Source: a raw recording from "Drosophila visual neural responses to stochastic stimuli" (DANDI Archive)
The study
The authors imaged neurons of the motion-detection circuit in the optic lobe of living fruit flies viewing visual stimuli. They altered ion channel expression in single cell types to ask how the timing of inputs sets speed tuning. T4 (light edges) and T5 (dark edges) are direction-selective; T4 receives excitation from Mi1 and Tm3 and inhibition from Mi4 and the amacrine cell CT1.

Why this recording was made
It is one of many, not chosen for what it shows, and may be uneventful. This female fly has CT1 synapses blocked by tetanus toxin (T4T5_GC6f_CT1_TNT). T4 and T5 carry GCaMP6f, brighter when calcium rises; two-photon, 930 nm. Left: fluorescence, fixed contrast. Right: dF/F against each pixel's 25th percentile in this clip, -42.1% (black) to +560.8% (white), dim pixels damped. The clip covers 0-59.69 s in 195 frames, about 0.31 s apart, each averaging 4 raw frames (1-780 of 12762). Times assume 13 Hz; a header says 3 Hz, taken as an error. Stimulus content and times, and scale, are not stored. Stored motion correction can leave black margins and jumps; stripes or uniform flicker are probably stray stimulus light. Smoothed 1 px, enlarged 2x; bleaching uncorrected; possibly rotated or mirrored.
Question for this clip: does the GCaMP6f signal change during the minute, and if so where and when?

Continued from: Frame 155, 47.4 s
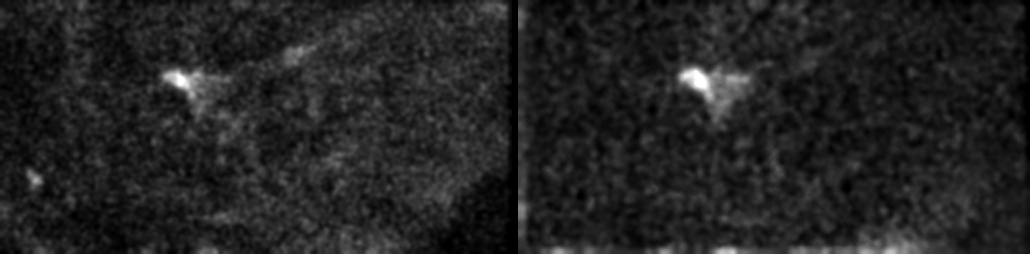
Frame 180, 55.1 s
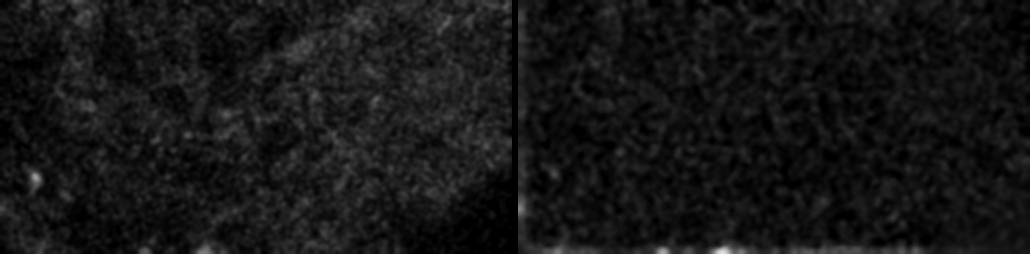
The wave of T4/T5 activity runs on to the far end before the neuropil goes quiet. At 47.7 s the terminal of 47.4 s is still intense, and a beaded chain of profiles now extends from it toward the far end, while a pair of long parallel neurites lights lower in the field, probably axons driven at the same time. At 48.0 s the terminal and chain have weakened, the paired neurites persist, and a patch glows at the far-end margin; at 48.3 s that patch is fading with a second one still farther out. This completes the passage begun at the edge at 46.2 s, so ordered recruitment again spans the field without CT1 release.

The terminal dims by 48.3 s, brightens weakly in place at 48.6 to 48.9 s and fades by about 50.2 s. A dip followed by a rise suggests a brief second drive rather than slow calcium clearance, though a small focus change could do the same. A short neurite low in the field outlasts the wave, to 48.6 s.

From 51.1 to 55.1 s dF/F is essentially flat apart from margin artefacts, the longest silence since this bout. The unlabelled corner dims to its opening level by about 50 s, as it would if stray light fell with a darkening screen. Blocked CT1 release again brings no visible sustained activity.

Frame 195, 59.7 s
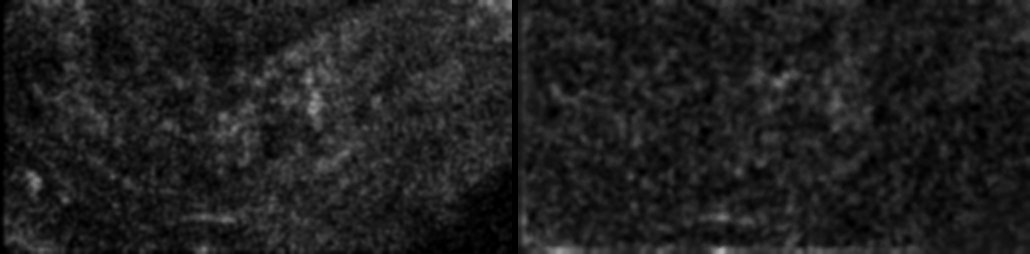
A weak, diffuse bout of T4/T5 activity ends the clip's long silence, without forming a compact front. Calcium stays near rest through 56.6 s, then rises faintly at 57.2 s along an oblique mid-field neurite running roughly parallel to the unlabelled border. By 57.8 s that neurite and a shorter one beside it are clearly raised. At 59.1 s they remain active while branched strands join on the side away from the dark corner. By 59.7 s these have largely faded, leaving small patches deeper in the neuropil and a thin neurite low in the field.

This repeats the weak sequence of 8.6 to 10.8 s about 49 s later: the oblique neurite comes first, then the same branched mid-field patch. Such a match in place and order makes drive by a repeating stimulus likelier than a chance focus change, though the margin patch opposite the dark corner also returns. The corner itself starts to brighten again at about 59 s.

Over the minute, then, activity is episodic, with waves in two opposite directions. Sites strongest in the first direction responded only weakly when travel reversed, and the reverse, so responses remain direction-dependent in this plane despite blocked CT1 release. Whether that selectivity is weaker than normal needs matched controls.

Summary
T4 and T5 dendrites compare inputs from neighbouring visual points, and their axons carry the result to direction-specific lobula plate layers. Depolarization admits calcium, which GCaMP6f reports with a lag. In this fly CT1 cannot release transmitter.

After a brief weak rise at 0.3 to 0.6 s, the processes rested until weak activity at 8.3 to 11 s. From 11.7 to 14.5 s, strong activity passed between neighbouring processes from the far end through mid-field to the edge, with traces to about 17.8 s. A broader bout, building at the edge from about 21 s, travelled the same way from 24.9 to 26.2 s and collapsed by 26.8 s. A band along the border at 32.6 to 33.8 s preceded a wave that went the opposite way, from near the edge at 33.8 s to the far end at 36.0 s. A second opposite-going wave ran from 46.2 to 48.3 s. Silence followed until weak neurite activity at 57.2 to 59.7 s, which repeats that of 8.6 to 10.8 s in the same places. Moving features crossing successive receptive fields probably drove these hand-overs.

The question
Yes: the GCaMP6f signal changes strongly, locally and episodically, and the movie answers this clearly. At 0.0 s the neuropil is near rest. At 13.5 s a mid-field cluster is intense; at 14.5 s the edge is. At 26.2 s the peak lies near the edge, at 34.5 s in mid-field and at 35.7 s at the far end; at 46.5 s an edge row and the tissue beside the dark corner are bright. Resting structures stay in register through the minute, which argues against drift for the main events. Weak and marginal rises are only partly resolved.

The timing is very probably set by the stimulus. Three other flies, two of them controls, have bouts at nearly the same elapsed times, and in one control and one Tm3-knockdown fly the travel direction also reverses between the 12 and 34 s bouts. The other two CT1-block flies do not share this timing, perhaps because they saw another sequence. The unlabelled corner brightens around the first and third bouts and dims around the second and fourth, probably from stray screen light. Bright edges driving T4 and then dark edges driving T5, first one way and then the other, would fit. What CT1 block altered cannot be answered from one fly.

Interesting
First, opposite waves use different tissue. The two waves of each direction run along a similar strip, and the strips for opposite directions lie side by side. Sites strong in the first wave reached a median of about a quarter of that response in the third, and sites strong in the third about a sixth in the first. Differently tuned layers are a good guess, and direction-dependent responses evidently persist without CT1 release; Mi4 and C3 also contact the same side of T4 dendrites (PMC7069908) and could help. Three puncta responded in both directions. Confidence is good for the spatial separation, moderate for layers. Aligned stimulus records, layer markers and matched controls would test whether selectivity is reduced.

Second, separate sites respond together: the edge row and the tissue beside the dark corner at 46.5 s, and several groups near 26 s. They may be different layers or retinotopic positions sharing a stimulus. Confidence is moderate for co-activation and low for identity. T4- or T5-specific drivers and receptive-field mapping would help.

Third, decay varies: the second bout collapses within about 0.6 s, whereas the edge patch of 14.5 s leaves a three-second trace and the terminal of 47.4 s dims, then brightens again. Repeated weak drive may explain the long traces better than slow clearance, but focus changes could contribute, so confidence is low. Brief isolated flashes, volumetric imaging and a calcium-insensitive reference fluorophore would separate these.

